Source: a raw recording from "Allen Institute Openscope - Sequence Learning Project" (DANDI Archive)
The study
Head-fixed mice on a running wheel passively watch three 2 s natural movie clips (A, B, C) during two-photon imaging of four visual cortical areas. Random-order sessions come before and after training on the fixed sequence A-B-C, to ask whether cortical neurons come to predict a learned sequence, and whether this is common to several areas.

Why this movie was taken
It is one of many recordings in the collection, not chosen for what it shows and possibly uneventful. Awake male mouse 684475 (109 days old, Cux2-CreERT2;Camk2a-tTA;Ai93), after 3 training sessions, 52 min into a random-order session; V1, 170 µm deep. GCaMP6f in upper-layer excitatory neurons brightens when a cell fires. Left: fluorescence, fixed contrast. Right: dF/F against each pixel's median in this clip, 0% black to 28% white; flickering speckle is noise. 142 frames, 0 to 59.26 s, about 0.42 s apart, each averaging 4 raw frames; motion-corrected, cropped, shrunk, smoothed. Pixels 1.2 µm. Stimuli change every 2 s; C is on at 0 s, then from 0.8 s: C C A A B C B A B grey B A C B grey A A B A C grey B C grey B C grey C grey B (last onset 58.8 s). Running speed 0 throughout.

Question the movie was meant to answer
Does fluorescence in this field change during the clip, where and when, and does any change relate to the clips or grey screen?

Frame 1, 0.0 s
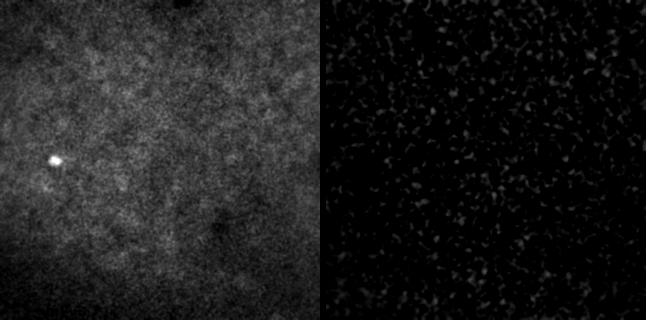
The field holds layer 2/3 excitatory neurons of primary visual cortex, embedded in a dense neuropil of dendrites and axons. In such cells, thalamic and recurrent cortical input drives spikes. Each spike opens voltage-gated calcium channels, and GCaMP6f brightens as it binds the calcium that enters, then fades over some hundreds of milliseconds as calcium is cleared. At about 0.42 s per frame, a short burst should appear as one or a few bright frames, and single spikes may be lost in noise. The experiment asks whether three days of seeing A-B-C changes how these neurons respond to each clip, now that the order is random and the mouse is still.

Clip C is on, yet no neuron stands clearly above its own median: dF/F shows only scattered speckle, including in the close-up. The tissue gives a dim, diffuse glow with few resolvable somata, as expected if most cells have low resting calcium and much of the signal is neuropil. Dark patches at the upper edge and lower centre are probably vessels. One compact body is very bright but has no dF/F counterpart, so it sits near its usual level; it may be a calcium-loaded or overexpressing cell, or autofluorescent material, rather than a neuron firing to C.

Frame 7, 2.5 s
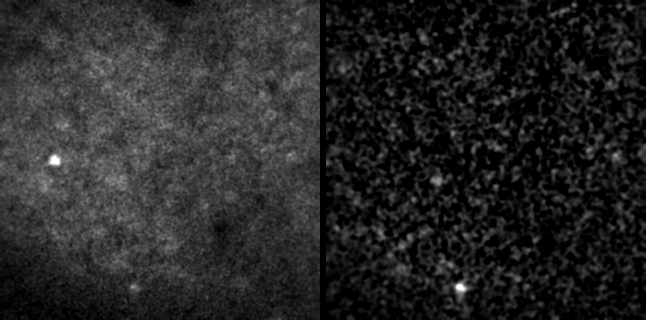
Upper-layer neurons become more active late in this second showing of C. The diffuse signal stays low through 1.7 s, then rises across most of the field at 2.1 s and remains up at 2.5 s. A rise this broad, shared by tissue between cells, probably reflects many dendrites and axons taking in calcium together as network drive increases, although a small brightness or focus shift could add to it.

Within it, one compact source near the lower edge starts faintly at 2.1 s and is strongly bright at 2.5 s, also in raw fluorescence. This is probably a neuron, or one of its processes, firing a burst. A weaker source nearer the centre follows the same two-frame course.

The rise comes about 1.3 s into the clip, but the preceding C showed nothing comparable at the same phase. One repeat cannot separate a variable visual response from spontaneous or arousal-linked activity; running is excluded. The constantly bright body does not join in.

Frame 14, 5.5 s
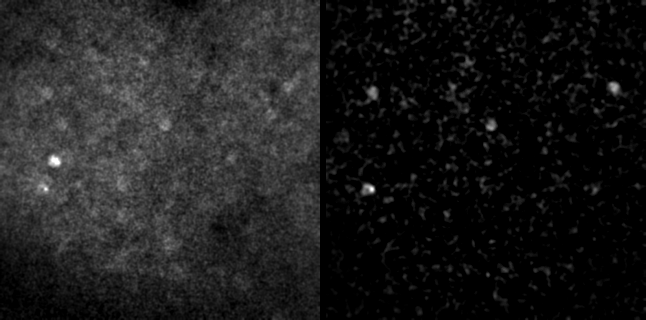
Small, mostly different sets of upper-layer neurons fire in turn, which is sparse coding rather than a shared field response. The lower-edge source is gone by 2.9 s, when two other cells flash near the centre, about as C restarts; both are gone at 3.4 s.

A lower-left neuron and a right-edge one start firing at 3.8 s, and by 4.2 s, about 1.4 s into this third C, roughly six scattered sources are bright, including a small elongated one at the upper right. Most vanish by 4.6 s, but the lower-left and left-central ones leave a faint trace, as expected when calcium is cleared after a short burst. The lower-edge source stays silent at this phase, which weakens the idea that it responds reliably to C.

After A begins at 4.8 s, a cell just below the constantly bright body rises at 5.0 s and strengthens by 5.5 s, joined by cells at the upper left and centre. A rounder upper-right source, some 4 µm from the one active under C, brightens too; it is probably a different cell or process, so one structure need not be answering both clips. The diffuse signal is now lower, probably reflecting weaker shared drive. Visual and spontaneous firing remain inseparable.

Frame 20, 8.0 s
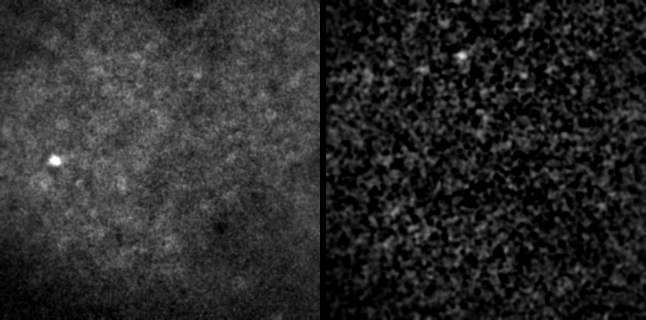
Upper-layer activity first falls away, then recovers through different neurons. The four cells firing at 5.5 s are back to baseline by 5.9 s, with A still on. The shared signal reaches its low at 6.3 s, then climbs through 8.0 s, probably as network drive to dendrites and axons returns, though a small focus or brightness shift could contribute.

A small source near the right edge flashes at 6.7 s, around the switch to the second A, and two weaker ones, one upper-central and one low in the field, follow at 7.1 s. Two neighbouring upper-central neurons then fire strongly together at 7.6 s; by 8.0 s one is weak and the other almost gone, the fast fall expected of GCaMP6f after a brief burst.

The pair fires about 0.8 s into this A, but was silent at that phase of the first, when other cells were active. The diffuse signal also differs, falling during the first A and rising in the second, which favours spontaneous fluctuation, though adaptation to the repeat is possible.

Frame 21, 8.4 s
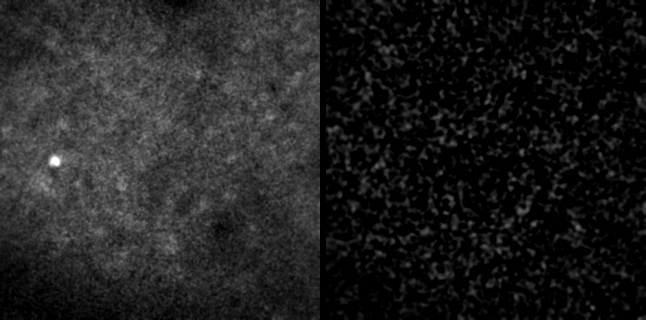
Upper-layer neurons fall quiet while the second A is still on. The last of the upper-central pair, still visible at 8.0 s, is indistinguishable from background at 8.4 s, so its calcium was cleared within about 0.8 s of the 7.6 s peak. That suggests a brief burst without sustained firing. No other cell replaces it: what remains in dF/F is at the level of the speckle.

The diffuse signal, which had been climbing since 6.3 s, drops by about 2.4% of baseline across most of the field in a single frame, back to its usual level. Shared drive to dendrites and axons may have ebbed, since GCaMP6f can fade this fast. The constantly bright body looks rounder and dims by a few percent as well, so a small change in overall brightness may add to the fall, but the fine structure of the tissue is as sharp as before, which gives no sign of a focus shift.

The clip has not switched, so the fall is not a response to a new stimulus. It could follow A's changing content or spontaneous fluctuation.

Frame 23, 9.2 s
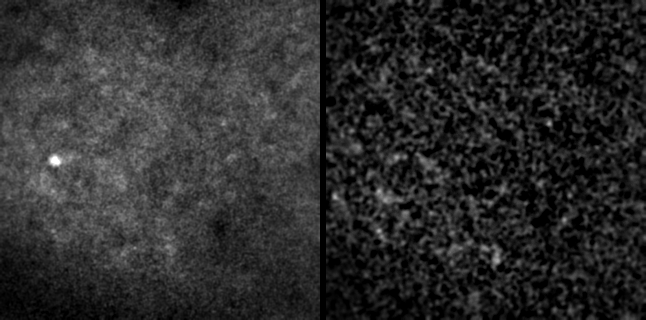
Layer 2/3 becomes active again around the switch from A to B at 8.8 s, first in single cells, then more widely. In the 8.8 s frame an upper-left neuron flashes, visible in raw fluorescence too, along with a source cut off by the top edge. Both are near background by 9.2 s, consistent with brief bursts. Frame averaging leaves it unclear whether they fired late in A or at B's onset.

At 9.2 s, about 0.4 s into the first B, the diffuse signal rises to about 3% above its usual level across most of the field. Faint patches stand out below and beside the constantly bright body and low in the field, more like neuropil or weakly active cells than strong somatic bursts. This delay allows for retina-to-cortex conduction and GCaMP6f's rise, so B could be driving shared input. However, the diffuse signal also rose mid-clip earlier, so spontaneous drive remains possible, and the bright body gains a few percent too, so a small change in overall brightness may add to it. Repeats of B are needed.

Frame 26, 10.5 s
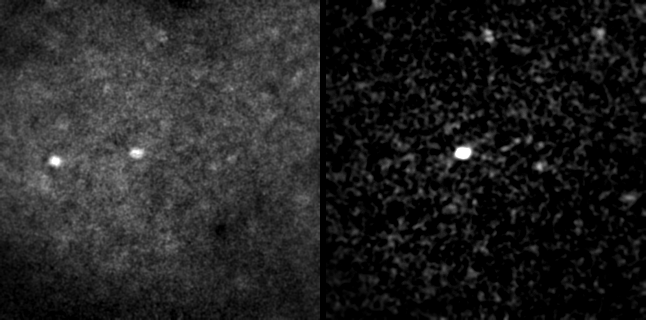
Layer 2/3 neurons fire one after another through the rest of this B, a sequence of different cells without a sustained population response. One neuron low on the left bursts at 9.7 s, about 0.9 s into the clip, and has nearly faded by 10.1 s, when two others, near the upper right edge and the left edge, brighten more weakly. Both are gone at 10.5 s, when a left-central neuron brightens abruptly beyond the dF/F scale and becomes obvious in raw fluorescence. Having been at background one frame earlier, it probably fired a strong burst. Several weaker sources along the top and to the right brighten with it.

The diffuse signal, raised at 9.2 s, has meanwhile fallen, so the strongest single-cell event occurs without a broad rise in neuropil. That argues against a general brightness change and favours cell-specific input.

B's changing content could recruit each cell at a different moment, but spontaneous firing would look the same in one showing. The next B can test whether these cells return.

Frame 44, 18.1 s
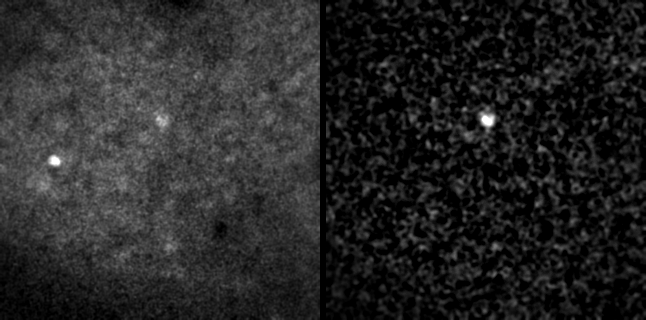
Layer 2/3 neurons keep taking brief turns, and some of those turns now repeat with a clip. The left-central neuron that burst at 10.5 s peaks at 10.9 s, 0.1 s after B gives way to C, then loses about half its signal per frame and is near background by 12.2 s: one burst being cleared, with no need for renewed firing. Late in the second B, at 14.7 s, the same place gives only a weak flicker, so B does not recruit this cell strongly each time. A left-edge neuron fires at 14.3 s, 1.5 s into that B; it was also active 1.3 s into the first.

In A, a right-edge cell is bright from 15.1 s and an upper-left one at 15.6 s, 0.8 s in, with another at the upper right. The first two lie where cells fired at 5.5 s, 0.7 s into the first A, so A's content may drive them, though the second A did not.

At 18.1 s, 1.3 s into the third B, an upper-central neuron bursts. The diffuse signal reaches its lowest level so far late in A (16.4 s), as it also fell late in both earlier A's. It is low near both B onsets and raised during each B, so shared input probably follows the clips.

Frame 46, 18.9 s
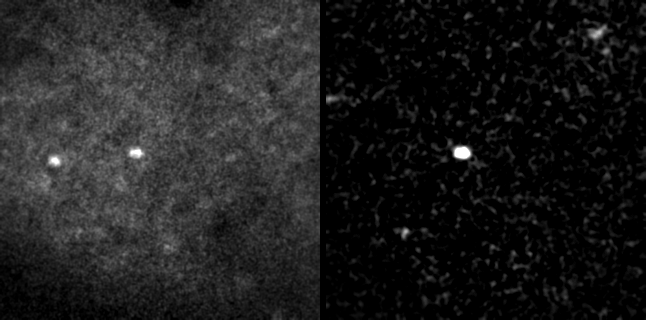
The left-central neuron fires strongly again as the third B ends, while activity in the surrounding tissue ebbs. It is at background at 18.1 s, bright at 18.5 s, and at 18.9 s rivals the constantly bright body in raw fluorescence. Because it starts before grey begins at 18.8 s, grey cannot have triggered it; the further rise probably reflects more spikes in the burst. The upper-central neuron is almost gone by 18.5 s, and an upper-right one flashes then weakens, so cells again take turns.

The burst sits within about a micrometre of the one at 10.5 s and began at the same moment, 1.7 s into B, so it is almost certainly the same cell. Late B has now driven it strongly on two showings of three, with only a weak flicker in the second.

The diffuse signal drops by nearly 3% at 18.9 s, perhaps as visual drive ends, and nothing in the tissue's sharpness points clearly to a focus shift. Later grey onsets can test this.

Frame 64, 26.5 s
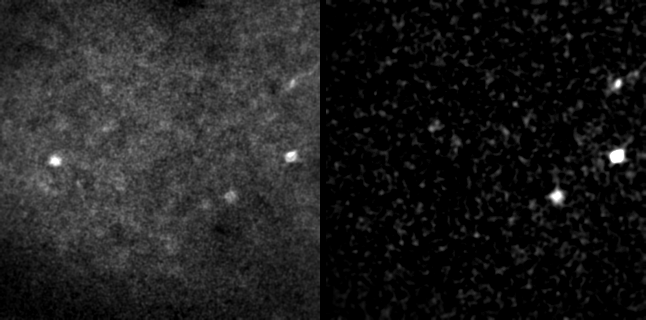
The left-central neuron now looks tuned to late B. It is at background at 21.4 s, then bursts at 22.7 s, 1.9 s into this B, in exactly the place seen at 10.5 and 18.5 s, and fades over three frames into A. Input from that part of the clip probably drives it, with spontaneous coincidence much less likely. The upper-central neuron of 18.1 s also returns, at 21.9 s, 1.1 s into B, so mid-B may drive a second cell.

Other cells still take turns. An upper-right neuron gives the strongest burst so far at 19.8 to 20.2 s, under grey, and bursts again at 21.0 s as B starts, so firing does not require a clip. The diffuse signal meanwhile climbs back to its usual level. A cell close beneath the constantly bright body bursts at 21.4 s, early in B; it lies about 10 µm above the one active under A and is probably its neighbour.

In C, a lower-right neuron and an upper-left one burst together at 25.6 s. At 26.5 s, late in C, the lower-right cell fires again with a strong right-edge one. An upper-right source with a thin process, probably a calcium-filled dendrite, brightens where an elongated source did late in C at 4.2 s.

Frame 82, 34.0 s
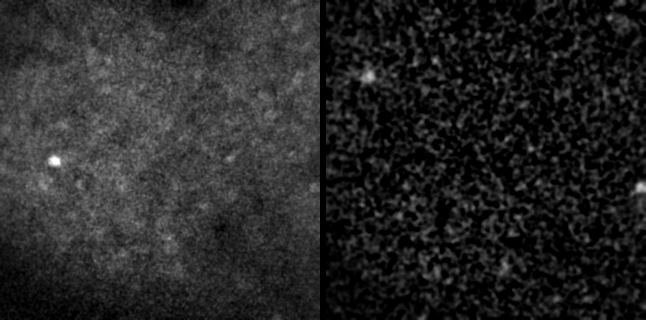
Two neurons now follow B with some regularity. The upper-central cell fires 0.9 to 1.4 s into B (27.7 and 28.2 s), its third B in a row, and the left-central cell is bright at 28.6 s, before grey begins at 28.8 s, and still at 29.0 s. Its burst therefore started in late B, which rules out a response to B switching off. From 29.4 s to the end of grey the population is almost silent.

About 0.3 s into A, at 31.1 s, three cells fire together: one low in the field, one at the upper left and one left of centre. All are strong at 31.5 s, when others join, including the upper-left cell that fired 0.7 to 0.8 s into two earlier A's, and they are gone by 32.4 s. The low and upper-left cells fire again at 33.2 s, 0.4 s into the repeated A, so this is a second burst and not slow clearance. Both were also weakly active 0.3 s into an earlier A, at 7.1 s. Early A probably drives them, strongly on some showings and hardly at all on others.

By 34.0 s the diffuse signal is higher but only weak upper-left and right-edge sources stand out, so shared drive and somatic firing separate again.

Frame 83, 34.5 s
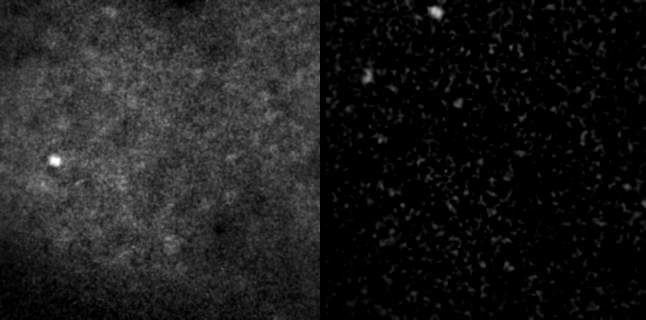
Layer 2/3 loses much of its shared activity late in this second A, while one neuron starts to fire. The diffuse signal falls by about 3% of baseline across almost the whole field within one frame. Against that fall, a neuron near the top edge, left of centre, goes from background to strongly bright and is visible in raw fluorescence, so it probably fired a burst driven by its own input. The upper-left cell fades only partly, by slow clearance or renewed spiking; the same place was active 1.2 to 1.6 s into the A at 24.0 to 24.4 s, so it may prefer late A. The right-edge cell is nearly gone.

The diffuse signal also fell between about 1.2 and 1.6 s into the earlier repeated A (8.0 to 8.4 s) and was low late in the first A and in the A before 16.8 s. Late A may therefore withdraw shared drive, which weakens my preference for spontaneous fluctuation there. A drop in screen light leaking into the detector would dim all tissue by the same amount, whereas these swings are larger where the tissue is brighter, so leak alone fits poorly.

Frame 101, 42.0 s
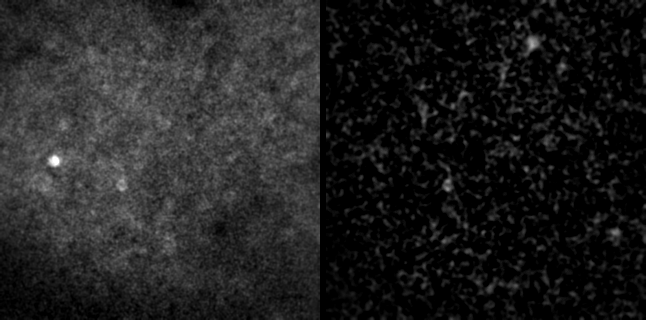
The same few neurons keep returning at fixed moments of the clips. In this B, the upper-central cell fires at 36.1 s, 1.3 s in, its fourth B running. The left-central cell rises at 36.6 s, 1.8 s in, and is still off the dF/F scale at 37.0 s. It starts before the switch and A follows here, not grey, so content near the end of B fits best.

A cell close beneath the constantly bright body, its soma ringed by indicator excluded from the nucleus, fires 0.5 to 0.9 s into B, as it did in the B at 21.4 s; its neighbour, not this cell, fired under A. A neuron right of and below centre fires at 35.3 s, early in B, but more strongly in A at 37.8 s, so it is not selective. The low cell that fired early in the last two A's fires again, 0.6 s into this one.

The shared signal peaks modestly at 39.1 to 39.5 s, early in C, as several cells fire strongly; it drops by 39.9 s and all have faded by grey onset. At 42.0 s, 1.2 s into grey, an upper-right neuron and a ring-shaped left-central soma are active, so some firing persists without a clip.

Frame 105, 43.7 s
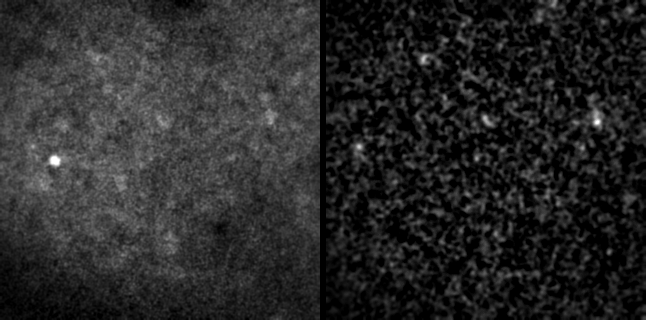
Layer 2/3 passes from sparse firing under grey to several active cells early in B. The upper-right neuron and ring-shaped soma active at 42.0 s are at background by 42.4 s, so their bursts were short. The 42.9 s frame, spanning B's onset, shows only a few weak sources, one near the upper-right corner. At 43.3 s, about 0.5 s into B, an upper-left neuron bursts strongly while the tissue around it stays dark, which points to input specific to that cell.

By 43.7 s that spot has weakened, and three other sources have appeared: a strong right-edge neuron, a left-edge cell beside the constantly bright body, at the place active midway through the first two B's, and a central soma seen as a crescent, as expected if indicator is excluded from the nucleus. This last one lies where the mid-B cell fired in the four preceding B's, and at the same phase, so B's content is probably driving it once more. The diffuse signal also rises, as it did during several earlier B's, probably through shared drive to neuropil.

The cell close beneath the bright body stays quiet at the phase when it fired in the preceding B, so its early-B response is at best unreliable.

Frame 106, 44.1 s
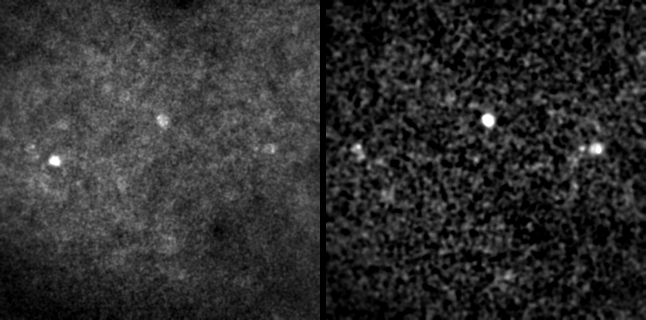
The mid-B neuron in layer 2/3 turns a weak signal into a strong burst about 1.3 s into B, as most of the cells around it change turns. Its crescent at 43.7 s becomes a full disc beyond the dF/F scale and stands out in raw fluorescence, so more spikes probably added calcium across the soma; saturation hides any dark nucleus. It burst at this same place and phase in each of the four preceding B's, which makes coincidence unlikely.

The diffuse signal rises further with it, to about 3.5% above its usual level, its highest so far, and does so around the cell as well as across the field. Shared drive to the neuropil therefore peaks together with this cell's own input, although the constantly bright body gains brightness too, so part of the rise may be a change in overall brightness.

The right-edge neuron has faded within one frame, while a separate neuron just below it bursts, with a small spot beside it that may be a process. The central and left-edge cells keep their places, so this is a handover, not tissue movement. The left-edge cell stays moderately bright, and the upper-left one is gone.

The left-central late-B candidate is not clearly active, but its bursts came later in the clip, so this does not yet test it.

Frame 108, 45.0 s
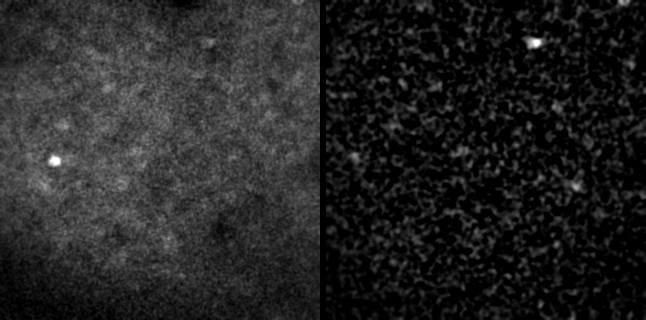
Layer 2/3 hands its activity to new neurons again as B ends and C begins at 44.8 s. The central neuron collapses from a saturated burst to a faint trace by 44.6 s and is gone by 45.0 s, so calcium cleared fast once spiking stopped. The right-hand cell has gone too. At 44.6 s an upper-left neuron and a lower-right one fire instead, and both are at background one frame later. Only the left-edge cell lingers, fading, by slower clearance or some renewed spiking.

By 45.0 s a neuron near the top, where one also fired under grey at 42.0 s, and a ring-shaped soma at the upper right corner are active. Only 0.2 s into C, these could be late-B spikes as easily as responses to C.

The left-central late-B candidate shows no clear burst here, though it was bright at this phase of five earlier B's. The upper-left cell of 44.6 s lies about 80 µm away and cannot be it. The cell therefore fails on this showing, or fires too few spikes to be seen, even though shared drive is at its strongest.

The diffuse signal stays high to the end of B and falls by about 2% at 45.0 s, probably as shared drive weakens when the clip changes.

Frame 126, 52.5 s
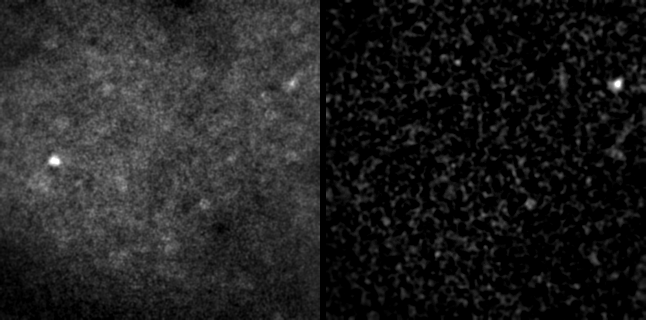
Several neurons now repeat with C. An upper-left one bursts 1.0 s into C at 45.8 s and again 0.9 to 1.3 s into the next C (51.7 and 52.1 s). The upper-right source with a thin process is bright 1.4 s into C at 46.2 s and 1.7 s in at 52.5 s, as it was late in C at 4.2 and 26.5 s; it has been silent in other clips and grey, so late C probably drives it. The upper-right cells that fired in A and under grey lie apart from it. A right-edge neuron that was bright late in C at 26.5 s also returns, weakly, at 46.7 s.

A cell right of and below centre fires at 47.1 s, just after grey begins, then grey leaves the population nearly silent until an upper-left soma appears at 48.8 s, too early for B to have reached cortex. At 49.6 to 50.0 s, 0.8 to 1.2 s into B, the diffuse signal rises, as in most earlier B's, and the central mid-B cell fires weakly at its usual phase, with a left-central ring-shaped soma. At 50.9 s, as B ends, the late-B cell's place shows only a weak one-frame glow, while a lower-left neuron bursts.

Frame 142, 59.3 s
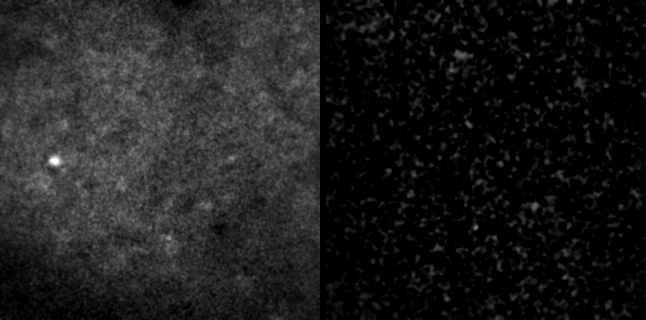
Upper-layer neurons keep firing one after another, and even grey does not silence them. A right-hand neuron bursts beyond the dF/F scale 1.0 s into grey (53.8 s), beside a weaker source, and is nearly gone by 54.2 s. An upper-left soma, faint at 53.8 s, then peaks at 54.2 s, 1.4 s into grey, so it is a fresh burst; the same place was active late in the previous grey.

In the last C, two neurons return on time. The upper-left one fires 1.1 s in (55.9 s), for the third C running, and the upper-right source with its process fires 1.5 s in (56.3 s), as it has late in five of eight C's. Both therefore look driven by C's content.

A neuron right of and below the centre is strong at 57.2 s, 0.4 s after C ends. It was also bright 0.2 to 0.3 s after C gave way to grey at 53.0 and 47.1 s, which would fit an off-response, but it has fired early in B and in A as well.

The diffuse signal is low in grey, higher during C, then low again to 58.8 s, so clip-driven neuropil input fits. At 59.3 s, 0.5 s into B, no soma fires strongly. Firing is sparse and partly locked to the clips; learned prediction is untested.

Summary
Layer 2/3 excitatory neurons of V1 integrate visual and local cortical input. Their spikes admit calcium, which GCaMP6f reports as flashes fading over some hundreds of milliseconds; single spikes are often missed in imaging of this kind (PMC8060029). Through this minute a few neurons at a time fired brief bursts, most gone within one to three frames, while most cells stayed quiet. Several returned at fixed moments of a clip. A left-central neuron burst at the end of B (10.5, 18.5, 22.7, 28.6 and 36.6 s), and an upper-central one about 1.2 s into B (18.1, 21.9, 28.2, 36.1, 44.1 and weakly 50.0 s). An upper-right source with a thin process fired late in C (4.2, 26.5, 46.2, 52.5 and 56.3 s). A low and an upper-left cell fired early in A (weakly at 7.1 s, strongly at 31.1, 33.2 and 37.4 s). Firing continued under grey, as at 20.2, 42.0 and 53.8 s. The diffuse signal, probably mostly neuropil, swung by a few percent and peaked at 44.1 s.

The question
Yes: fluorescence changes in scattered somata and in the diffuse signal, and part of the change follows the clips. Of 60 active places, 11 were locked to a stimulus more tightly than 99% of shuffled orders would give, where about 0.6 are expected. Locking is probabilistic: the late-B cell fired strongly in five of eight complete B's, the mid-B cell in six, the late-C source in five of eight C's, the early-A cells in three or four of seven A's. That is how V1 is known to answer natural movies, with sparse, well-timed but stochastic episodes (PMC8397750). Other bursts show no relation to the stimulus. The diffuse signal was about 1.4% higher 0.9 to 1.3 s into B than at that phase of other stimuli, and tended to dip late in A and stay slightly low in grey. Its swings do not follow image sharpness and are larger in brighter tissue, against a focus shift or uniform screen leak, but the constantly bright body shares them, so some change in overall brightness may contribute. Learned prediction and comparison between areas are untested by this clip alone.

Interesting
First, the late-B cell could encode B's ending or, since C followed B in training, anticipate C. In two other recordings of this field in the same mouse, one made before any training, a neuron at the matching place fired at the end of every complete B (14 of 14) and at no other phase of any clip. Its tuning therefore does not need training, and B's content is the likelier driver. Whether training changed its strength is open; showing B's last part alone would test content directly.

Second, single cells and shared drive can part or agree. The 10.5 s burst came as the diffuse signal fell and a top-edge neuron fired during the drop at 34.5 s, but the mid-B cell burst at 44.1 s as the diffuse signal peaked. The mid-B rise and late-A dip of the diffuse signal recur in those two other recordings, so they are probably stimulus-driven and not learned. Neuropil-corrected traces with pupil and brightness controls would separate the sources.

Third, the constantly bright body showed no burst of its own, only small swings with the surrounding tissue, though its core is partly clipped in the fluorescence view. In the other recordings thin processes radiate from it, so it is probably an indicator-filled or calcium-loaded cell and not debris. Emission spectra, a depth stack and later histology could decide.

